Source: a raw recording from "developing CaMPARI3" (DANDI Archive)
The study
CaMPARI is a fluorescent calcium sensor that violet light converts permanently from green to red while calcium is high. It also dims reversibly on binding calcium, the opposite sign to GCaMP. The authors expressed CaMPARI1 and candidate variants in mice with viral vectors and compared them by two-photon imaging of living visual cortex.

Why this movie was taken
It is one of many recordings made to compare variants. Mouse phpV12-2 (P60, sex not recorded) received variant 12 by retro-orbital injection of a PHP.N-capsid virus. It was recorded during visual stimulation (type and timing not stored), 130 µm deep by the recording's name, at 950 nm and 30 Hz. Left: fluorescence; active neurons should darken. Right: same area, fall below each pixel's 85th percentile in noise units, so dimming is white. The clip runs 0 to 59.6 s, 150 frames about 0.4 s apart, each averaging 12 raw frames (1404-3203 of 9640), smoothed in space and time. It is a 172x172 px crop, enlarged 2-fold, placed using the authors' traces, so not a random sample. Scale unknown. Motion and bleaching are uncorrected; noise mottle, movement or vessel shadows can also appear on the right.

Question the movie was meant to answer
Does this variant's fluorescence change in the living cortex during visual stimulation, and if so, where and when?

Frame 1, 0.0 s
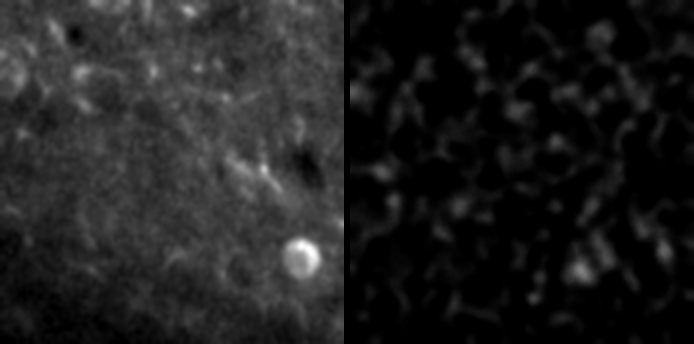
The tissue is living mouse visual cortex, at a depth that probably falls in upper layer 2/3, where neuronal cell bodies sit in a dense felt of axons and dendrites. The virus, delivered through the blood, has left neurons making the sensor in unequal amounts. One round soma is loaded far more heavily than its neighbours, with a bright rim around a slightly dimmer centre, as expected if the sensor is kept out of the nucleus. Other cells are faint rings or dark discs against diffuse neuropil, and short bright strands are probably dendrites. The dark oval gap may be a capillary or an unlabelled cell.

When a neuron fires, calcium enters through voltage-gated channels and binds the sensor's calmodulin, which grips its partner peptide and dims the fluorophore. As calcium is pumped out, brightness should return. No violet pulse is described, so the test is of this reversible dimming during visual stimulation.

At this moment no neuron is convincingly active. The dimming map holds only weak, scattered patches, and none fills the outline of the bright soma. They look like noise mottle, although small neuropil signals cannot be excluded. Low calcium is therefore plausible, but one frame cannot establish it.

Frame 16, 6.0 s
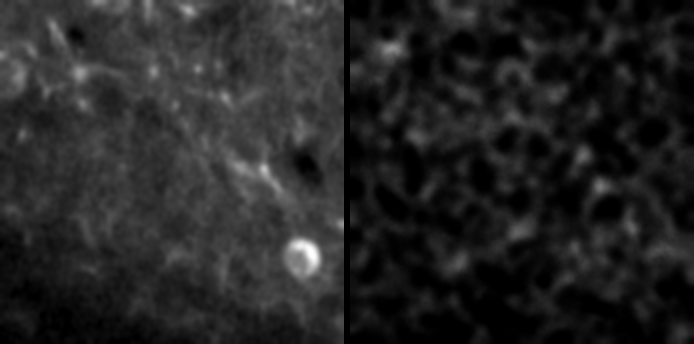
The neuropil may be starting a shared calcium rise, but the evidence is still weak. Through 4.8 s the dimming patches stay faint and keep changing place, although one faint ring-shaped soma at the upper left edge has already slipped by about 3% since 3.2 s while the felt around it has not. At 6.0 s the dimming becomes denser and joins into a mesh across much of the tissue, strongest in the upper half, as the diffuse felt between cells falls by about 1%. If real, this would fit many axons and dendrites admitting calcium together, as visual drive or a change in arousal can cause in cortex.

A small shift in focus is a serious alternative: the heavily loaded soma's centre darkens slightly relative to its rim over the same second. This soma loses about 2% of its brightness, no more than the felt around it, so it gives no sign of firing of its own. The stimulus timing is unknown, so the mesh cannot be called a visual response; it must persist and then recover to be convincing.

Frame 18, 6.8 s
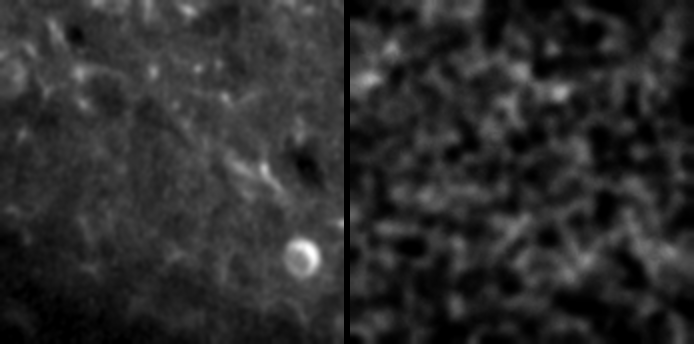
The neuropil's possible calcium rise has grown rather than faded. Over 0.8 s the dimming thickens stepwise and spreads from the upper tissue into the middle and lower felt, while the sensor fluorescence between cells falls by about another 1%. A few patches hold their place from 6.4 to 6.8 s, unlike the earlier wandering mottle, although temporal smoothing contributes to that persistence. If this is calcium, many axons and dendrites are probably loading together; in other recordings from this layer of visual cortex, gratings drive strong, widely coherent neuropil signals [PMC5519560].

One cell body is beginning to stand out: the ring-shaped soma at the upper left edge falls by nearly 4% from 6.0 to 6.8 s, against less than 1% for its surroundings, as early spiking would do. The heavily loaded soma dims only about as much as the felt.

A broad fall need not be calcium. Tissue moving in depth could cause it, and so could blood: gratings also lower the fluorescence of calcium-blind GFP in visual cortex, probably because vessels absorb more light [PMC12119086]. Recovery is needed, but recovery alone would not exclude these.

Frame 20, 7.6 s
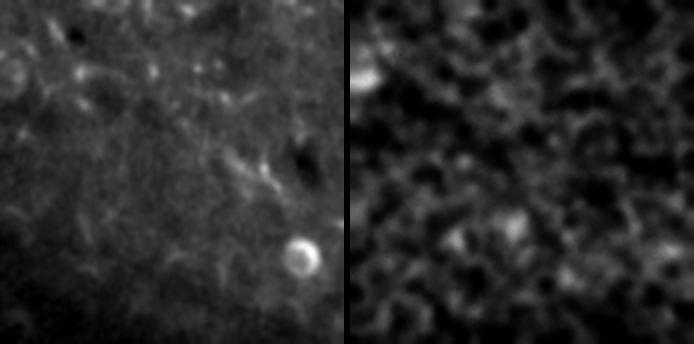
A single cell body now gives the best candidate for neuronal firing so far. The faint, ring-shaped soma at the upper left edge keeps dimming through 7.2 and 7.6 s, strongest on its lower part, while the surrounding felt stops falling and begins to recover. Its brightness has dropped by about 6% since 6.0 s, against less than 1% for its surroundings. A rise that builds over about 1.6 s in one soma fits calcium accumulating during a burst of spikes and binding the sensor faster than pumps clear it. The tissue shows no measurable sideways shift, but a local change in depth remains possible.

The neuropil's dimming mesh passes its peak at about 7.2 s and thins, especially in the upper tissue, so its shared change is partly reversing, as a brief calcium rise, a passing movement or a vessel's light absorption would. Two compact patches strengthen in the lower middle without clear cells beneath them. The heavily loaded soma has dimmed by about 4%, much like the felt around it, so nothing marks it out as firing.

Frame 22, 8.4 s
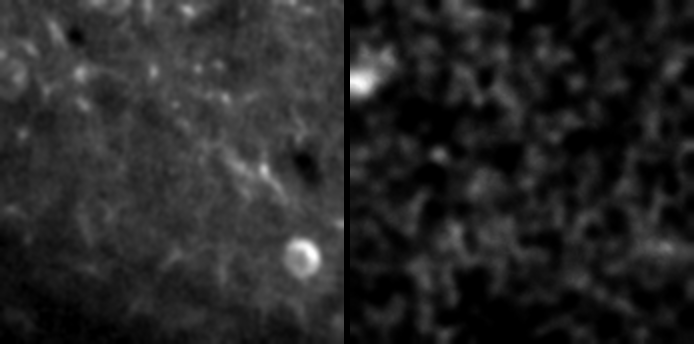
The upper-left soma is probably near its calcium peak, with entry and removal close to balance. Its dimming persists through 8.0 s and is strongest and fullest at 8.4 s, about a tenth of its recorded brightness; most of that fall came by 7.6 s, so the signal is now levelling off. The upper and lower halves of the ring darken by similar amounts, about 8% each, which fits calcium filling the whole cell better than a sliding edge. A weaker lobe reaches up and away from the cell, near a short bright strand, and could be a proximal dendrite or noise. Sustained or repeated spiking, or slow sensor kinetics, could hold the signal for this long.

Meanwhile the neuropil's shared change keeps reversing: the mesh thins further and the two compact lower-middle patches soften. Because the soma stays dim as its surroundings recover, a whole-field focus shift, vessel shadow or bleaching explains it poorly.

The heavily loaded soma is already brightening again with the felt. It carries only a weak dimming streak across its upper part that runs past its outline, more like a slight edge shift than firing.

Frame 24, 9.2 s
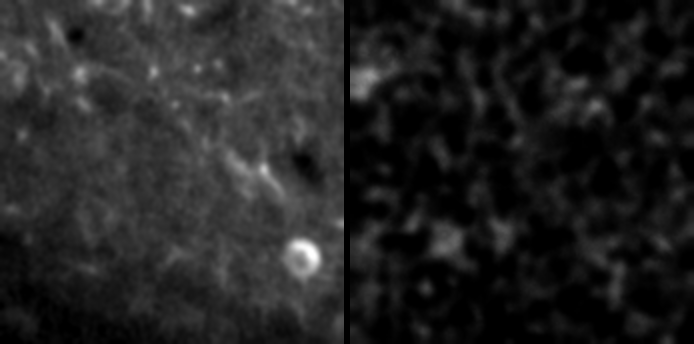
The upper-left soma has probably passed its calcium peak and begun to clear the load. Its dimming weakens at 8.8 s and again at 9.2 s, still over the cell but paler and less full, and the lobe leading away from it fades too. A rise over roughly 2 s followed by a graded fall in one place fits spiking that slows or stops while pumps and exchangers remove calcium and the sensor's calmodulin releases it. This partial recovery strengthens the firing reading and argues against bleaching.

A second candidate appears in the lower middle. By 8.8 s its dimming has gathered into a soma-sized patch with a slightly hollow centre, about 6% deep against 2% around it, and it persists at 9.2 s as the surrounding neuropil quietens further. A small dark disc bordered by thin bright strands lies there, so this may be a weakly labelled neuron whose nucleus lacks sensor. The heavily loaded soma simply recovers with its surroundings.

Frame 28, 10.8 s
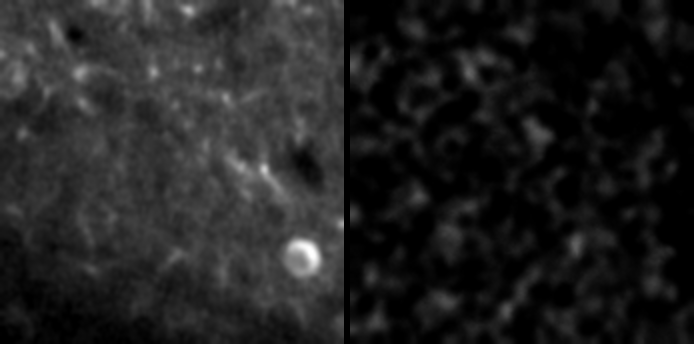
The upper-left soma has probably cleared most, but not all, of its calcium load. Its dimming is still visible at 9.6 s, drops sharply by 10.0 s and is little more than mottle at 10.8 s, yet the cell stays about 4% below its brightness at 3.2 s while the felt around it is nearly back. Counting from 6.0 s, the episode is a rise of about 2.4 s and a fast fall of about 2 s. Such a course fits a burst of spiking followed by calcium extrusion and release from the sensor's calmodulin, with continued low firing or slow release leaving the residue, though smoothing blurs these times.

The heavily loaded soma keeps almost the same balance of centre and rim across this interval, so a lasting shift in depth is not an obvious explanation for the recovery, although a small local one cannot be excluded.

The lower-middle candidate fades slowly over the dark disc and its bordering strands, a graded recovery that fits a real transient but does not prove one. A small patch in the central neuropil strengthens from 10.4 to 10.8 s, too briefly to call activity. The surrounding felt shows no renewed shared dimming.

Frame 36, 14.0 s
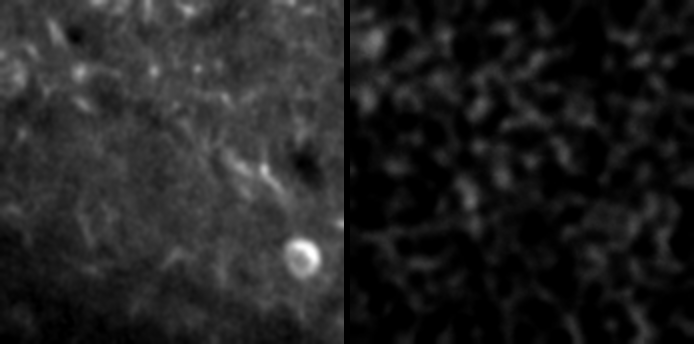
The neuropil may be starting a second shared calcium rise, about 8 s after the first. From 12.0 to 12.8 s the tissue is mostly quiet; by 14.0 s the dimming has become denser and more connected, mainly in the upper half, while the felt between cells loses a fraction of a percent. Repeated input to many axons and dendrites could do this, but two rises do not establish a rhythm, and the stimulus times are unknown. Unlike at 6.0 s, the heavily loaded soma's centre barely changes against its rim, so a matching depth shift is not evident; a change in blood absorption would leave no such mark and remains possible.

The upper-left soma shows no convincing second burst by 14.0 s. It has stayed about 4% below its early brightness, with weak dimming along its lower edge from 12.0 to 12.8 s that eases by 13.6 s. A stronger patch then grows above the cell, not over it, so it could be a nearby process, movement or noise. The central patch has gone by 12.0 s and was probably mottle.

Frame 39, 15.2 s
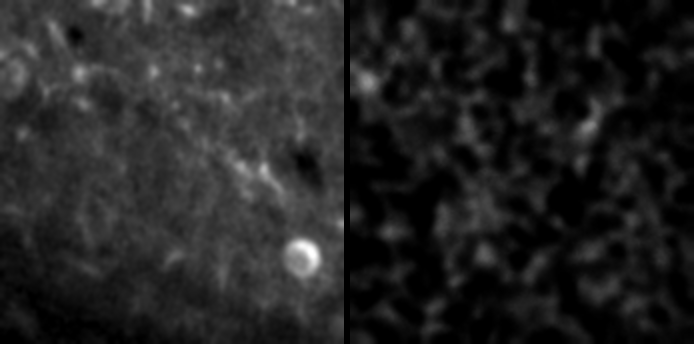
The upper-left soma is probably starting a second calcium rise. Dimming that lies mainly along its lower edge at 14.0 s is centred over the cell by 14.8 s and becomes compact and stronger at 15.2 s, as its brightness falls by 3 to 4% while the surroundings start to recover. Renewed spiking would do this, with calcium entering and binding the sensor faster than pumps clear it. As in the first episode, the soma strengthens just after the neuropil's mesh, which would suit shared input recruiting this cell. However, the heavily loaded soma's centre brightens slightly against its rim over the same interval, so a small depth shift could be altering the ring too.

The neuropil's change spreads into the lower tissue by 14.4–14.8 s, then thins in the upper half. A short oblique streak above the branched process strengthens from 14.8 to 15.2 s and may be a dendrite, but no matching process is clear. The patch above the upper-left soma has faded, so it was probably not a sustained dendritic response.

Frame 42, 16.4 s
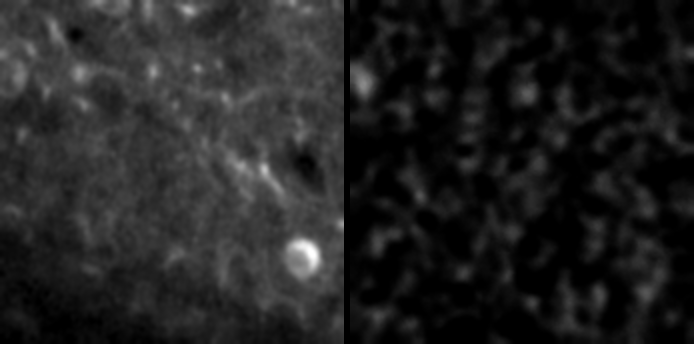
The upper-left soma is probably holding its calcium high, with entry through channels still matching or outpacing removal. Its dimming stays strong from 15.2 to 16.4 s, broadening and settling more squarely over the cell, and its ring looks slightly fainter in the sensor fluorescence. Continued spiking would sustain this, although slow calcium release by the sensor could prolong a shorter burst.

Meanwhile the neuropil's shared change keeps fading: the patchy dimming in the central felt breaks up by 16.0 s. That this one soma outlasts its surroundings, as in the first episode, favours activity of its own over bleaching or a uniform brightness change. A depth shift still competes, because the heavily loaded soma's centre remains filled in and faint curved outlines near it become clearer by 16.4 s.

The oblique streak weakens at 15.6 s and is lost by 16.0 s, so the suggested dendrite gains no support. A small patch in the upper middle has no clear cell beneath it and is probably mottle.

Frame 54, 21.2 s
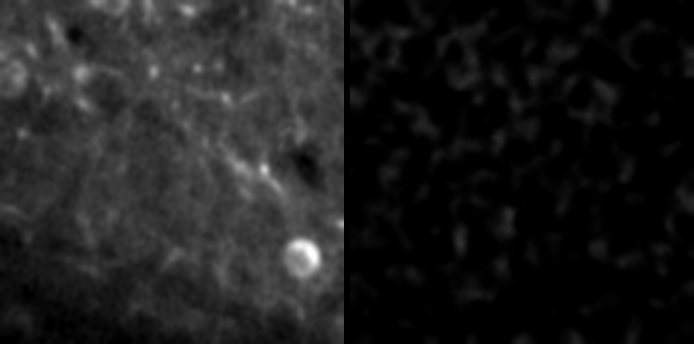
The upper-left soma has probably stopped its second burst and cleared most of the calcium. Its dimming is still strong at 17.2 s, loses its compact shape by 18.0 s, and then lingers as weak, shifting patches until it is gone at 21.2 s, when its ring looks slightly brighter. The steep part of the fall takes about 1.5 s, similar to the first episode, as expected if pumps and exchangers remove calcium and the sensor's calmodulin lets go. A second reversible dimming in the same cell strengthens the case for activity, but without stimulus times it cannot be called visual.

At 18.0 s weak dimming again lies between this soma and the short bright strand, as at 8.4 s. This recurrence makes a proximal dendrite slightly more plausible, but the signal is barely above mottle.

The neuropil falls to nearly its quietest state by 21.2 s, so most processes are probably near resting calcium. Faint, patchy dimming over the heavily loaded soma at 20.4 s does not last, which fits edge movement better than firing.

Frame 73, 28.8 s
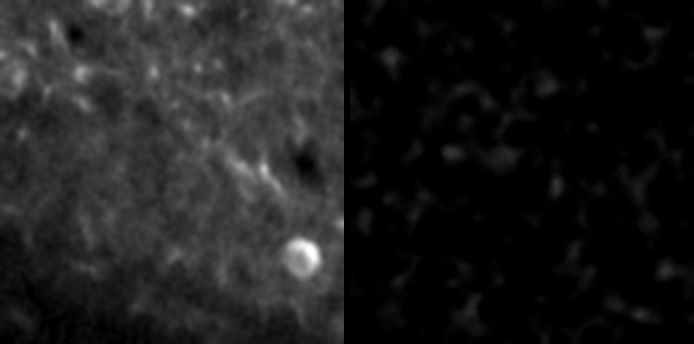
The upper-left soma probably had a third, briefer calcium rise and then returned to rest. Quiet at 21.2 s, it dims by about 4% to a peak at 22.4 s, and by 23.6 s only a weak streak remains beside it. This is shorter than the earlier episodes, as a smaller burst of spikes cleared by the usual pumps would be. The neuropil thickens only slightly at the same moment, by about half a percent, and thins with the cell, so the soma does not outlast its surroundings this time. A second patch just below and beside the cell has no clear process beneath it, and a brief tissue shift could produce both.

This soma's three rises began near 6, 14 and 21.5 s, which hints at recurrence every 8 s or so. The neuropil supports that less well: its change near 22 s is no larger than a shallow dip that follows at 25.6–26.0 s, off that rhythm. Repeated stimuli could pace the cell, but so could arousal or movement, and no stimulus times are available.

Apart from that dip, patches from 24.8 to 28.8 s are weak and keep changing place. By 28.8 s the upper-left soma is as bright as at its earlier best, so its calcium is probably at baseline. The heavily loaded soma shows no strong dimming of its own.

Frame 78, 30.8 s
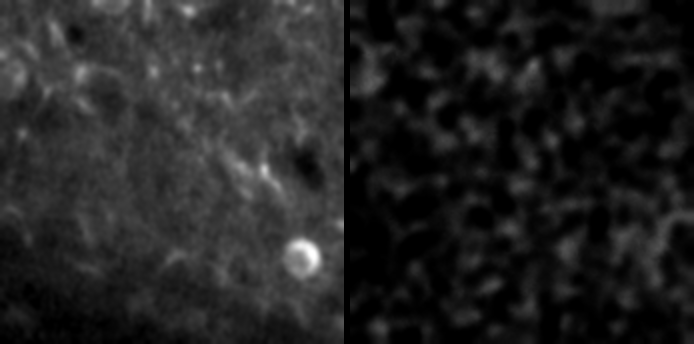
The neuropil is probably starting another clear shared calcium rise, the largest since the first. The tissue is nearly silent at 29.6 s; weak dimming gathers in the lower felt at 30.0 s, then a mesh covers most of the field by 30.4 s and thickens at 30.8 s, as the sensor fluorescence between cells falls by nearly 2%.

The upper-left soma joins in: dimming settles over it at 30.4 s and strengthens at 30.8 s, a fall of about 5% from 29.6 s, consistent with renewed spiking. Its onsets near 6, 14, 21.5 and now 30 s make an 8 s recurrence of this cell more convincing than that of the neuropil, whose change near 22 s was slight. Such spacing would suit visual drive: in published CaMPARI recordings from this cortex, 4 s gratings alternated with 4 or 8 s of grey [PMC9871923]. Whether that schedule applies here is a guess without stimulus times.

A shared fall paced by a stimulus need not be calcium alone, since gratings also lower calcium-blind GFP fluorescence, probably through blood absorption [PMC12119086]. Tissue movement competes too, because the heavily loaded soma's centre darkens against its rim, although it does so just before the mesh appears. A curved band of dimming grows beside this soma, not over it, and could be neuropil, a process bordering an unlabelled cell, or a shifting edge.

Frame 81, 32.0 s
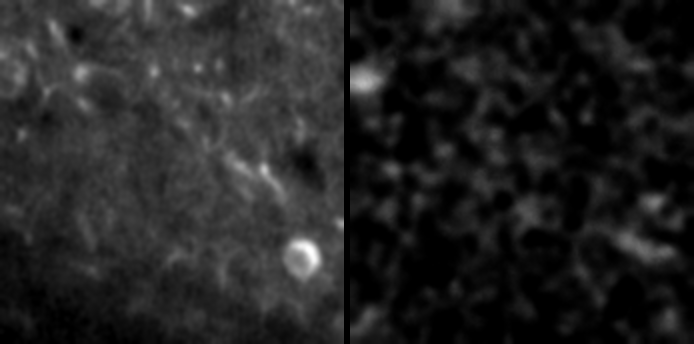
The upper-left soma is probably loading calcium in a fourth episode and outlasting the shared neuropil change, as in its first two. Its dimming is loose at 30.8 s, broadens at 31.2 s, then condenses over the cell by 31.6 s and is strongest at 32.0 s, about 8% below its brightness at 29.6 s. Meanwhile the mesh, densest at 31.2 s, thins between the cells. This lag of about 0.8 s behind the neuropil would suit shared input driving spikes, with somatic calcium building faster than pumps remove it; slow sensor kinetics could add to the delay.

The heavily loaded soma has dimmed by 3 to 4% with the felt. It also carries a strengthening oblique band across its upper part that extends beyond both sides, much like the streak at 8.4 s. Dimming that ignores the cell's outline suggests an edge shift rather than firing. The curved band of 30.8 s has not lasted, which weakens the idea of an active process there. A depth shift therefore still competes, but a whole-field one would not let this one soma keep falling while its surroundings recover.

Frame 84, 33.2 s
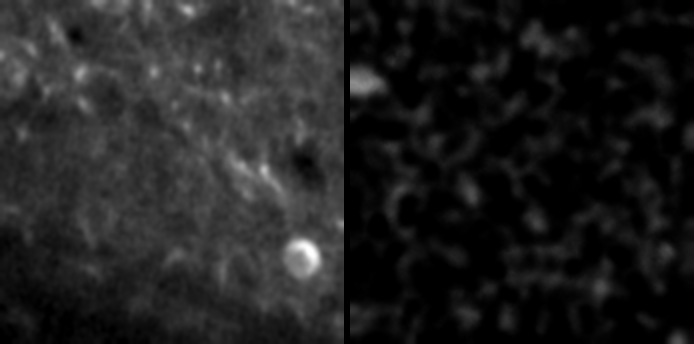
The upper-left soma is probably still holding its calcium high while the processes around it return toward rest. Its dimming is only slightly paler at 33.2 s than at 32.0 s and keeps its place over the lower part of the ring, so entry through channels roughly matches removal, or the sensor is releasing calcium slowly. The neuropil's mesh thins sharply between 32.4 and 32.8 s, and the felt between cells brightens a little. This is the third of four episodes in which the soma outlasts its surroundings, which supports firing of its own after shared input.

The heavily loaded soma's oblique band breaks up at 32.4 s and is gone by 32.8 s, confirming that it was not a sustained response. Its centre fills in over the same interval and faint cell outlines appear in the lower tissue, so depth is probably shifting back. The upper-left soma stays dim through that shift, which makes movement a weaker explanation for its signal, though not an excluded one.

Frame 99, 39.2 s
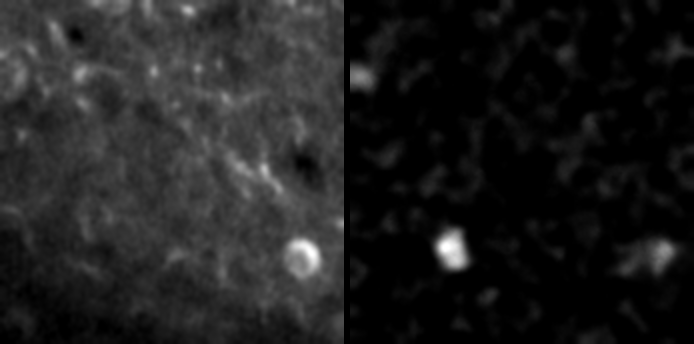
A cell in the lower tissue is probably firing strongly, with calcium entering faster than it can be cleared. Only weak specks lie there at 37.2 s; a soma-sized patch of dimming forms by 38.4 s and is compact and very strong by 39.2 s, about 10% deep while the felt around it changes by less than 1%. This is the clearest local response so far. It sits over the small dark disc bordered by thin strands where the hollow patch appeared near 9 s, and it darkens in two lobes along the disc's border, as a thin shell of labelled cytoplasm around a sensor-free nucleus would. So this is probably the same weakly labelled neuron, responding again. The sharp local onset argues against bleaching, vessel absorption or a whole-field shift.

The upper-left soma does not fully clear its fourth load: it recovers about halfway by 34.4 s, dims again to a compact patch at 36.0–36.8 s as strong as its second episode, relaxes slightly and dips once more by 39.2 s. The neuropil thickens briefly with it at 36.0 s but hardly at 39 s. The rise at 36 s falls off the 8 s rhythm, so this cell is not driven by that cycle alone.

The heavily loaded soma falls about 3% below its surroundings by 39.2 s, over both centre and rim, with a tail running past its outline. Because centre and rim fall together, a small calcium rise is now possible, though too shallow to be sure.

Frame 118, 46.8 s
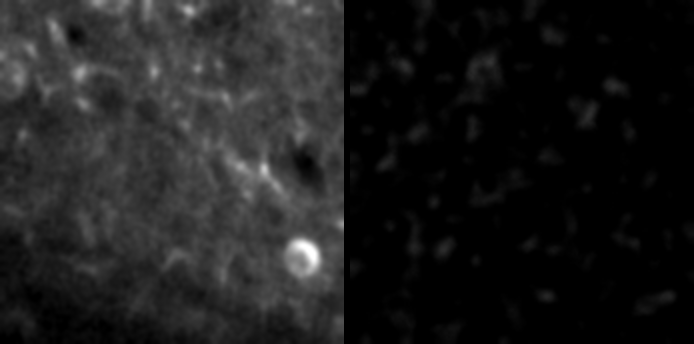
The active lower cell has probably stopped firing and cleared its calcium, and the field is now close to rest. Its dimming eases by about a third from 39.2 to 40.8 s, holds there until about 42.0 s without leaving its place, then disappears by 43.2 s. The hold suggests that spiking continued or resumed at a lower rate; the final clearance takes only about 1.2 s, so this cell's extrusion and the sensor's release need not be slow. This local, complete recovery supports a calcium transient.

The heavily loaded soma's shallow dimming shares this course, lingering to about 42 s and ending by 43–44 s, while the balance of centre and rim hardly changes. That fits a small whole-cell calcium rise at least as well as movement in depth.

The upper-left soma's dimming loosens into a band leading away from the cell at 40.4 s and is lost by 41.6 s. It is bright at 44.0 s, then dips by about 4% near 45 s, a weak and brief change that could be a small burst. A compact patch in the central neuropil at 40.8 s is gone by 42.4 s, with no clear cell beneath it.

The neuropil carries only a thin mesh at 40.4–41.6 s and weak mottle near 46 s, so it gives no support to an 8 s shared drive here, although the upper-left soma's dip comes close to that time.

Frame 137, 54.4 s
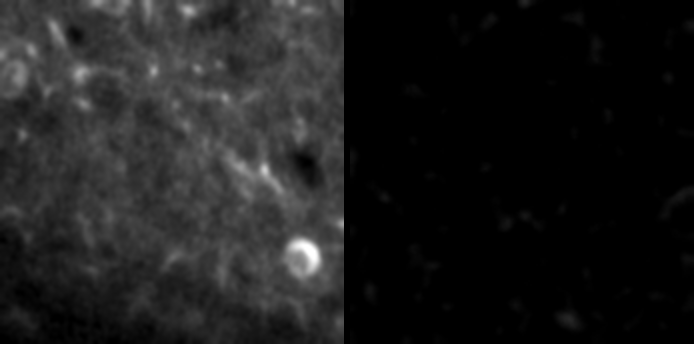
The cortex here is probably resting: by 54.4 s the neuropil reaches about its quietest state so far, so most axons and dendrites are likely near baseline calcium. A faint mesh thickens slightly at 48.0–49.2 s, mainly in the upper felt, but its patches change place and are gone by 52.0 s, so it is little more than mottle. Neither the upper-left soma nor the lower cell dims again, which suggests that both are silent or firing too little for this sensor to report.

A rise was due near 54 s on the 8 s rhythm, and neither the neuropil nor the upper-left soma shows one. Stimuli that drive these cells may have stopped or changed, or the responses may have adapted.

Bleaching is not shaping the record, because the tissue has brightened by about 1 to 2% since the start. That slow brightening, whether from falling calcium or a gentle drift in focus, also makes this silence look deeper, since dimming is judged against each point's brighter moments. The heavily loaded soma again has a darker centre against its rim, yet no mesh accompanies it, so depth movement alone explains the earlier shared dimming poorly. The thin arc beyond this soma is probably noise or an edge shift.

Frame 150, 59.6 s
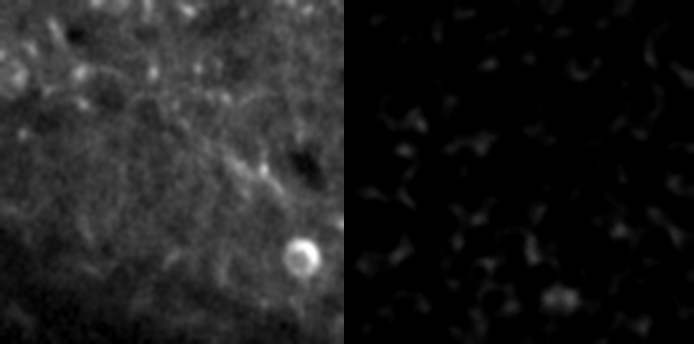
The neuropil may be starting another weak calcium rise after its longest quiet spell. Almost nothing dims through 56.8 s, when the tissue is at its brightest; scattered patches appear by 58.0 s and become denser by 59.6 s, after the felt between cells has lost about 1%. The patches keep changing place and stay thinner than the earlier meshes, and the onset falls off the proposed 8 s rhythm, so regular drive gains no support.

A soma-sized patch forms in the lower tissue by 59.6 s, about 5% deep, with no clear cell beneath it. It lies several cell widths from the neuron active near 39 s, so it would be a different, weakly labelled cell beginning to fire, or chance mottle; the clip ends before it can persist or recover. The upper-left soma stays undimmed and is now at its brightest. The heavily loaded soma's centre darkens against its rim, so a depth shift may contribute.

Overall, two cells give the best evidence that this variant reports calcium in vivo: the lower cell by its single deep, isolated dimming at 39 s, and the upper-left soma by its repeated, reversible dimming. Their link to the visual stimulus remains untested here.

